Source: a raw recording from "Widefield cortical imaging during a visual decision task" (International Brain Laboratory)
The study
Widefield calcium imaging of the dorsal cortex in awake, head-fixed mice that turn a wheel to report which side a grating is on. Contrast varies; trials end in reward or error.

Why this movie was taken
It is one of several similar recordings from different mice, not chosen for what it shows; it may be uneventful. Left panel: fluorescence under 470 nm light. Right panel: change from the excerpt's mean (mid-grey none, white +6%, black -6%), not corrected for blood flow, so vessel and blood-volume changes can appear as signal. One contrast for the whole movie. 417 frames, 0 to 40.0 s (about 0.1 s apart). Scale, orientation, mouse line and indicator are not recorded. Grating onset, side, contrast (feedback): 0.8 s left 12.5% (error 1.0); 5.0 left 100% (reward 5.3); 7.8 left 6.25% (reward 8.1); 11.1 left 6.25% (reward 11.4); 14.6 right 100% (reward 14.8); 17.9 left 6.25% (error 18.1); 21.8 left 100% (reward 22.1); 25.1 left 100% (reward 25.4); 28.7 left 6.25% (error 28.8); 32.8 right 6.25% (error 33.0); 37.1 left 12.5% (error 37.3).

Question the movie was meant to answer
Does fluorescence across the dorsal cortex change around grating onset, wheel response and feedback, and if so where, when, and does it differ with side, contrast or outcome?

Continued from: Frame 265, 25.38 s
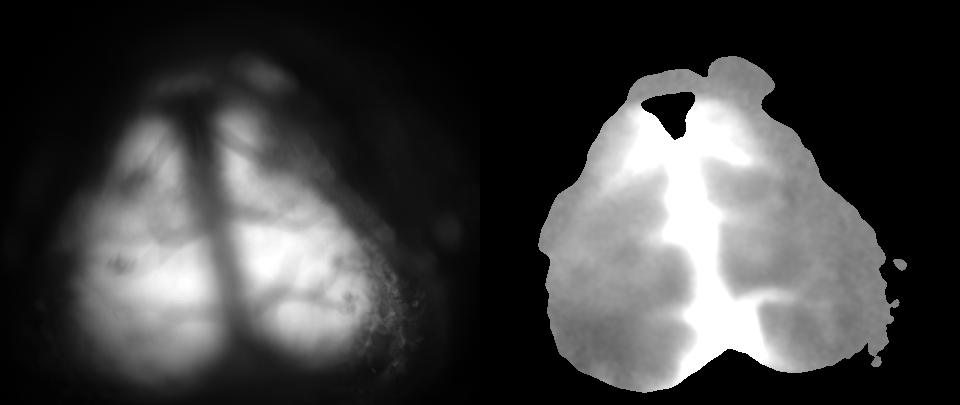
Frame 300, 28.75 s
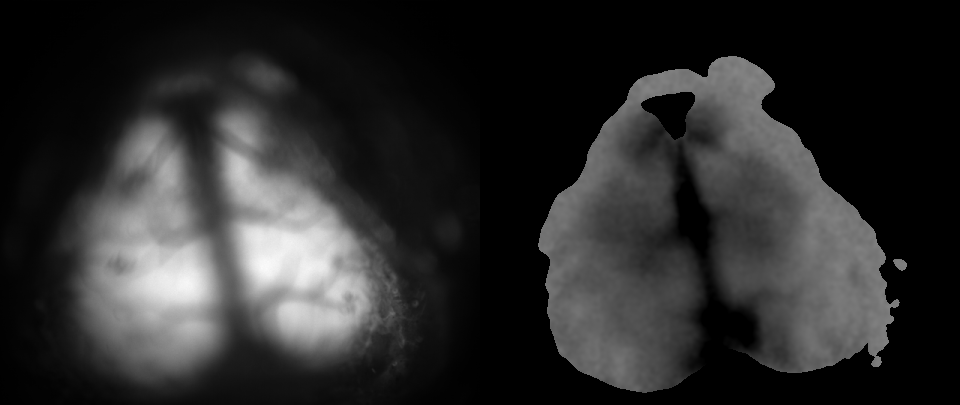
Licking again probably keeps the brain or its veins displaced: the side branches recover by 25.96 s, but the sinus pulses every 0.4 s or so and stays very bright to about 26.6 s, over a second after reward, and is dark by 27.12 s. All six rewards so far have had this prolonged phase; neither error has.

Limb somatomotor neurons respond only weakly. One hemisphere has a small patch at 25.96 s and the other at 27.12 s, when the first has faded, perhaps as different limbs move. The second appears after the sinus signal ends, which favours calcium.

Compact posterolateral patches, probably lateral visual or neighbouring sensory cortex, light up strongly on one side at about 26.8 s and the other at about 27.4 s, well before the next grating. Such spots are therefore ongoing activity, and at about 5% they exceed the 1 to 3% posterior imbalances that followed the 100% gratings, which is why I do not treat those as proven visual responses.

By 28.75 s limb cortex is low and the sinus very dark, about 0.05 s after the faint left grating. With the error listed at 28.8 s, the mouse probably committed to its turn before seeing much of the grating.

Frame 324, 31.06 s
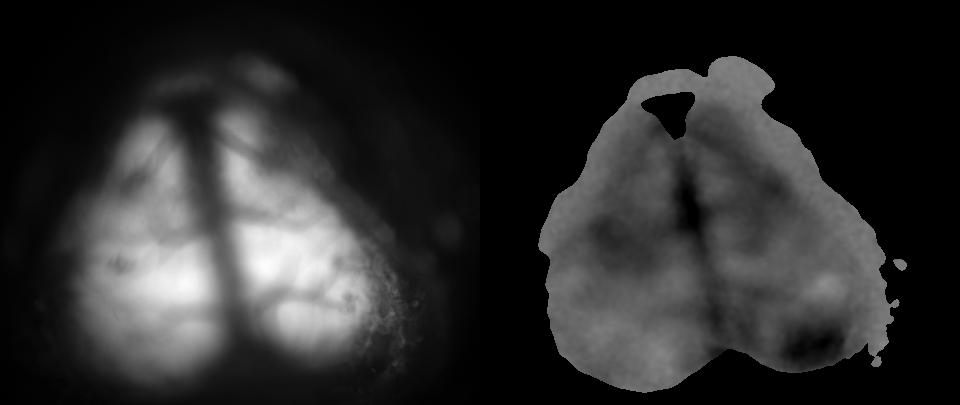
Neurons across most of dorsal cortex probably fire together in the largest event so far. First comes the usual response sequence. The veins flash from 28.85 to 29.04 s, around the error, and are back to average by 29.13 s, when limb somatomotor patches light up on both sides; this again suits a wheel turn. The flash is over before the large event begins, so this third error too lacks the prolonged venous phase seen after rewards.

Then, within one 0.1 s frame at 29.42 s, fluorescence saturates the display across frontal, mid-hemisphere and medial posterior cortex, and it extends laterally by 29.90 s, with local peaks of roughly 6 to 12%. Cortex itself brightens, while the surface vessels keep their pattern, so calcium fits better than displacement; the sinus brightens too, by scattered light or movement. A vigorous movement or arousal surge is plausible. Abnormal synchronous discharges in some GCaMP lines are also large and bilateral, but they are described as brief, repeat every few seconds and usually spare visual cortex [PMC5604087]. This event is single, stays above half its height for about 0.8 s and includes posterior cortex, so it is not typical, though not excluded.

The event subsides between 30.0 and 30.5 s, leaving for a moment a compact anterolateral patch in one hemisphere and medial and posterior patches in the other. That same posterior, presumably visual, region then turns deeply dark from 30.77 s, without a mirror counterpart, as limb cortex also sinks by 31.06 s. Local silencing or delayed blood inflow after intense firing could explain it.

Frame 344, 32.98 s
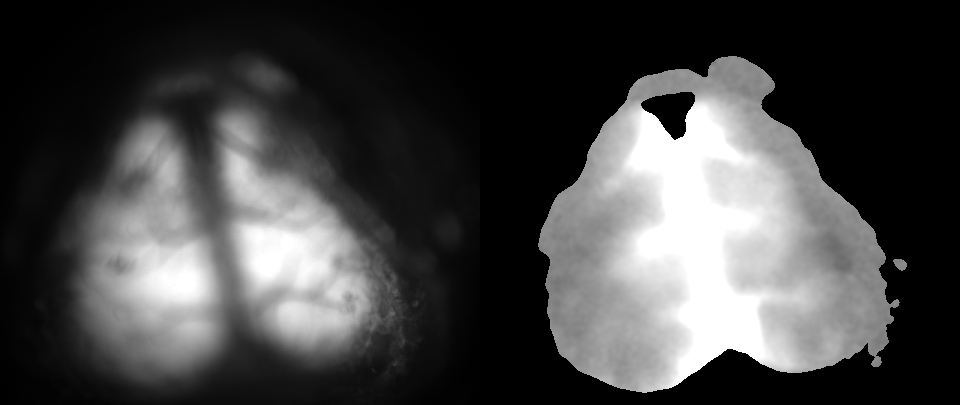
Limb or trunk somatomotor neurons in both hemispheres probably fire for a movement between trials. A brief venous lightening at 31.92 s, strongest at the posterior end of the sinus, comes first, and the patches appear by 32.02 s, peak at 32.31 s, more intensely on one side, and are fading by 32.69 s, before the 32.8 s grating. The sinus is again darker than the surrounding cortex while the patches peak, so this is one of the clearer calcium events. These patches lie posteromedial to the territories that were darkest at 31.73 s, perhaps hindlimb or trunk rather than forelimb, so a postural shift could occur while the wheel stays still.

The one-sided dark posterior patch is deepest near 31.0 s and recovers gradually, reaching near average by 31.92 s, while limb cortex and sinus go on darkening until 31.73 s, so it follows its own local course.

By 32.98 s the sinus and draining veins flash intensely, at about the error. An error alone can therefore accompany a flash this strong, supporting the wheel turn as trigger; its duration will test the licking idea. No one-sided visual response to the faint right grating is distinguishable.

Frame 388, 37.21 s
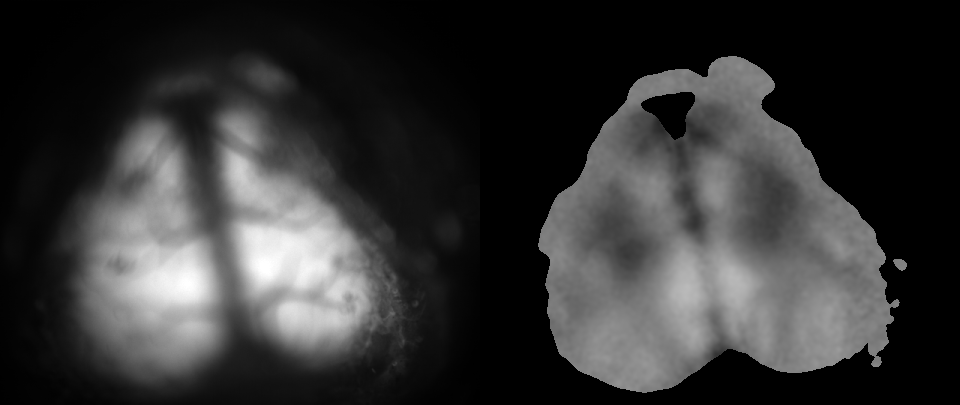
Limb somatomotor neurons in both hemispheres probably fire with the wheel turn, then quiet as local vessels dilate. The venous flash ends by 33.37 s, within 0.4 s of the error, and at 33.65 s one hemisphere has a large, strong patch and the other two smaller ones. This fourth error therefore has only a brief venous flash, like the three before it, which strengthens the idea that licking sustains the longer phase after rewards.

By 34.42 s much the same sites are dark, and stay so at 35.10 s with only mild sinus darkening. Such local reversal suits blood inflow added to reduced firing. By 35.77 s these sites recover, one weakly active, while the sinus and its posterior end turn very dark, so the sinus and limb signals follow partly separate processes. Limb cortex dims again, broadly, by 36.54 s.

At 37.21 s, 0.1 s after the left grating, medial parietal or retrosplenial strips are bright on both sides. Their symmetry and earlier appearance between trials favour a quiet internal state over a visual response.

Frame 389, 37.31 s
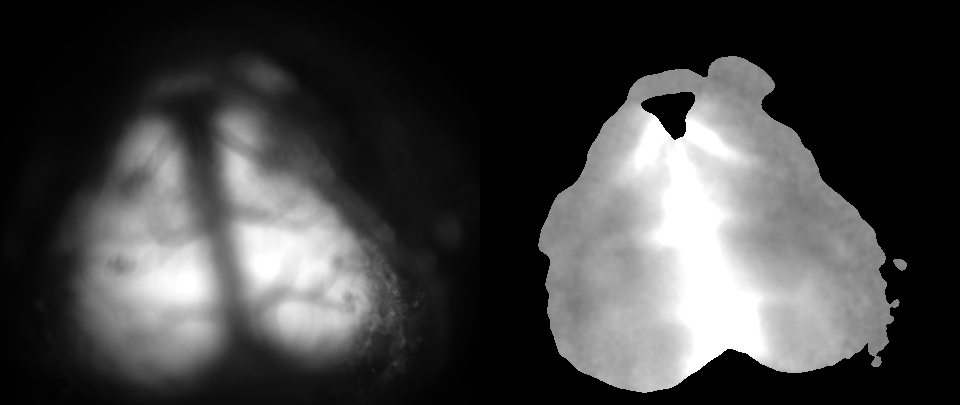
The brain probably shifts in depth again, or its veins briefly empty, as the mouse finishes a very fast wheel turn. Within one 0.1 s frame, at about the 37.3 s error, the sinus and its frontal and side branches go from average or below to far above it in both hemispheres, while lateral cortex changes much less. The sinus still looks dark in the raw fluorescence, yet it gains more light in absolute terms than the brighter cortex beside it. Light scattered from firing neighbours therefore cannot be the whole cause; less absorbing blood over that tissue, or a changed optical path, fits better.

The flash spreads over the medial parietal or retrosplenial strips, so their quiet-state activity can no longer be followed. Limb somatomotor cortex rises from clearly low to near its average on both sides, without a distinct burst. Presumed visual cortex shows no clear one-sided response to the 12.5% left grating. With the error only about 0.2 s after onset, the mouse probably launched this turn before visual signals could guide it much.

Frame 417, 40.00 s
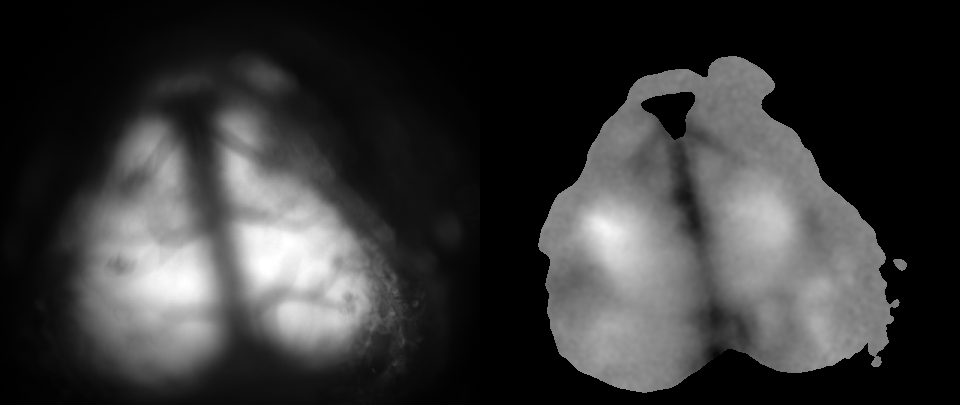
Limb somatomotor neurons in both hemispheres probably fire with the wheel turn, quieten after the error, then fire again for a movement between trials. Limb patches reach about 5% at 37.5 s, are weak by 37.79 s and give way to dimming by 38.17 s and compact dark territories at 38.65 to 39.13 s. Reduced firing and delayed blood inflow could both contribute. Medial frontal patches and one hemisphere's lateral and posterolateral cortex stay brighter meanwhile, so the quieting is regional.

The sinus is back to its average by 37.60 s and dark by 37.79 s. The venous flash has thus been brief after all five errors, which further supports licking as the cause of the longer phase after rewards.

At 39.42 s the sinus and frontal cortex flash without a task event, limb patches are strong on both sides by 39.81 s, and at 40.00 s they are fading but still bright while the sinus is dark. Displacement by a spontaneous movement, followed by limb-related calcium, fits this order. Across the excerpt, movement-linked signals dominate. Posterior cortex leans toward the side opposite the strongest gratings, but no single trial gives a confirmed visual response.

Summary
Calcium entering spiking neurons brightens the indicator, while blood absorption and brain displacement also alter fluorescence. Presumed limb somatomotor cortex was the most active region. It fired near many responses (about 1.25, 18.4, 29.1 and 33.7 s), after some rewards (6.44, 11.7, 15.4 s), and without a task event (4.13, 32.3, 39.8 s), sometimes mainly in one hemisphere. Movement probably drove it, although the mouse is not visible. The same territories often dimmed about a second later (19.6 to 20.2, 34.4 s), suiting quieter neurons plus blood inflow. Medial parietal or retrosplenial strips and posterolateral patches brightened between bursts, probably with internal state. The sinus often darkened before gratings (17.9, 25.1 s), then flashed around responses by up to 20% of its own brightness, without sideways image motion, probably as the brain shifted in depth or veins emptied. At 29.4 to 30.0 s, most visible cortex brightened together, then the event subsided by about 30.5 s.

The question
Partly. Fluorescence changes reproducibly around the response and feedback: in all 11 trials the veins flash, beginning at or up to 0.2 s before feedback (0.96, 8.08, 37.31 s), and limb somatomotor cortex often follows (1.25, 18.46, 33.65 s). Similar sequences without a task event (3.9 to 4.2, 39.4 to 39.8 s) favour movement as the cause. In other mice steering a wheel, contralateral visual cortex responds within about 50 ms, and widespread bilateral activity precedes movement [PMC8324299]. A visual response to grating onset is only suggested here. After all three 100% left gratings, posterior cortex of the same hemisphere gained about 1 to 3% on its mirror site within 0.3 to 0.5 s, and after the 100% right grating posteromedial cortex of the opposite hemisphere did. Some faint gratings, and moments without one, gave imbalances as large, and venous flashes overlap the response. Side and contrast effects cannot be settled from two right gratings and few repeats. Outcome differs mainly in how long the venous signal lasts.

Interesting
First, the venous signal lasted more than a second after all six rewards, often in pulses, but ended within about 0.4 s after all five errors. Licking may move the brain or change venous volume. The difference is convincing in this mouse, its cause less so. One other mouse in the dataset (FD_14) shows a similar long phase after most rewards, but FD_28 shows it after errors instead and FD_36 has no consistent pattern, so it is not general. Lick timing, 405 nm imaging and reward omission could test it.

Second, near-global activation for about 0.8 s around 29.8 s left a deeply dark posterior patch in one hemisphere at 31.0 s. This could be vigorous movement, arousal or, less typically given its single occurrence and posterior reach, abnormal synchronous discharge [PMC5604087], with later local silencing or blood inflow. I am confident of the event, not its cause. Face video, pupil size, electrophysiology and haemodynamic correction could distinguish them.

Third, limb bursts were often lopsided, and the stronger hemisphere changed (6.44, 9.42, 10.48 s). Different limbs may lead different movements; this is plausible but untested. Paw tracking with wheel velocity, and mapping by limb stimulation, would test it.

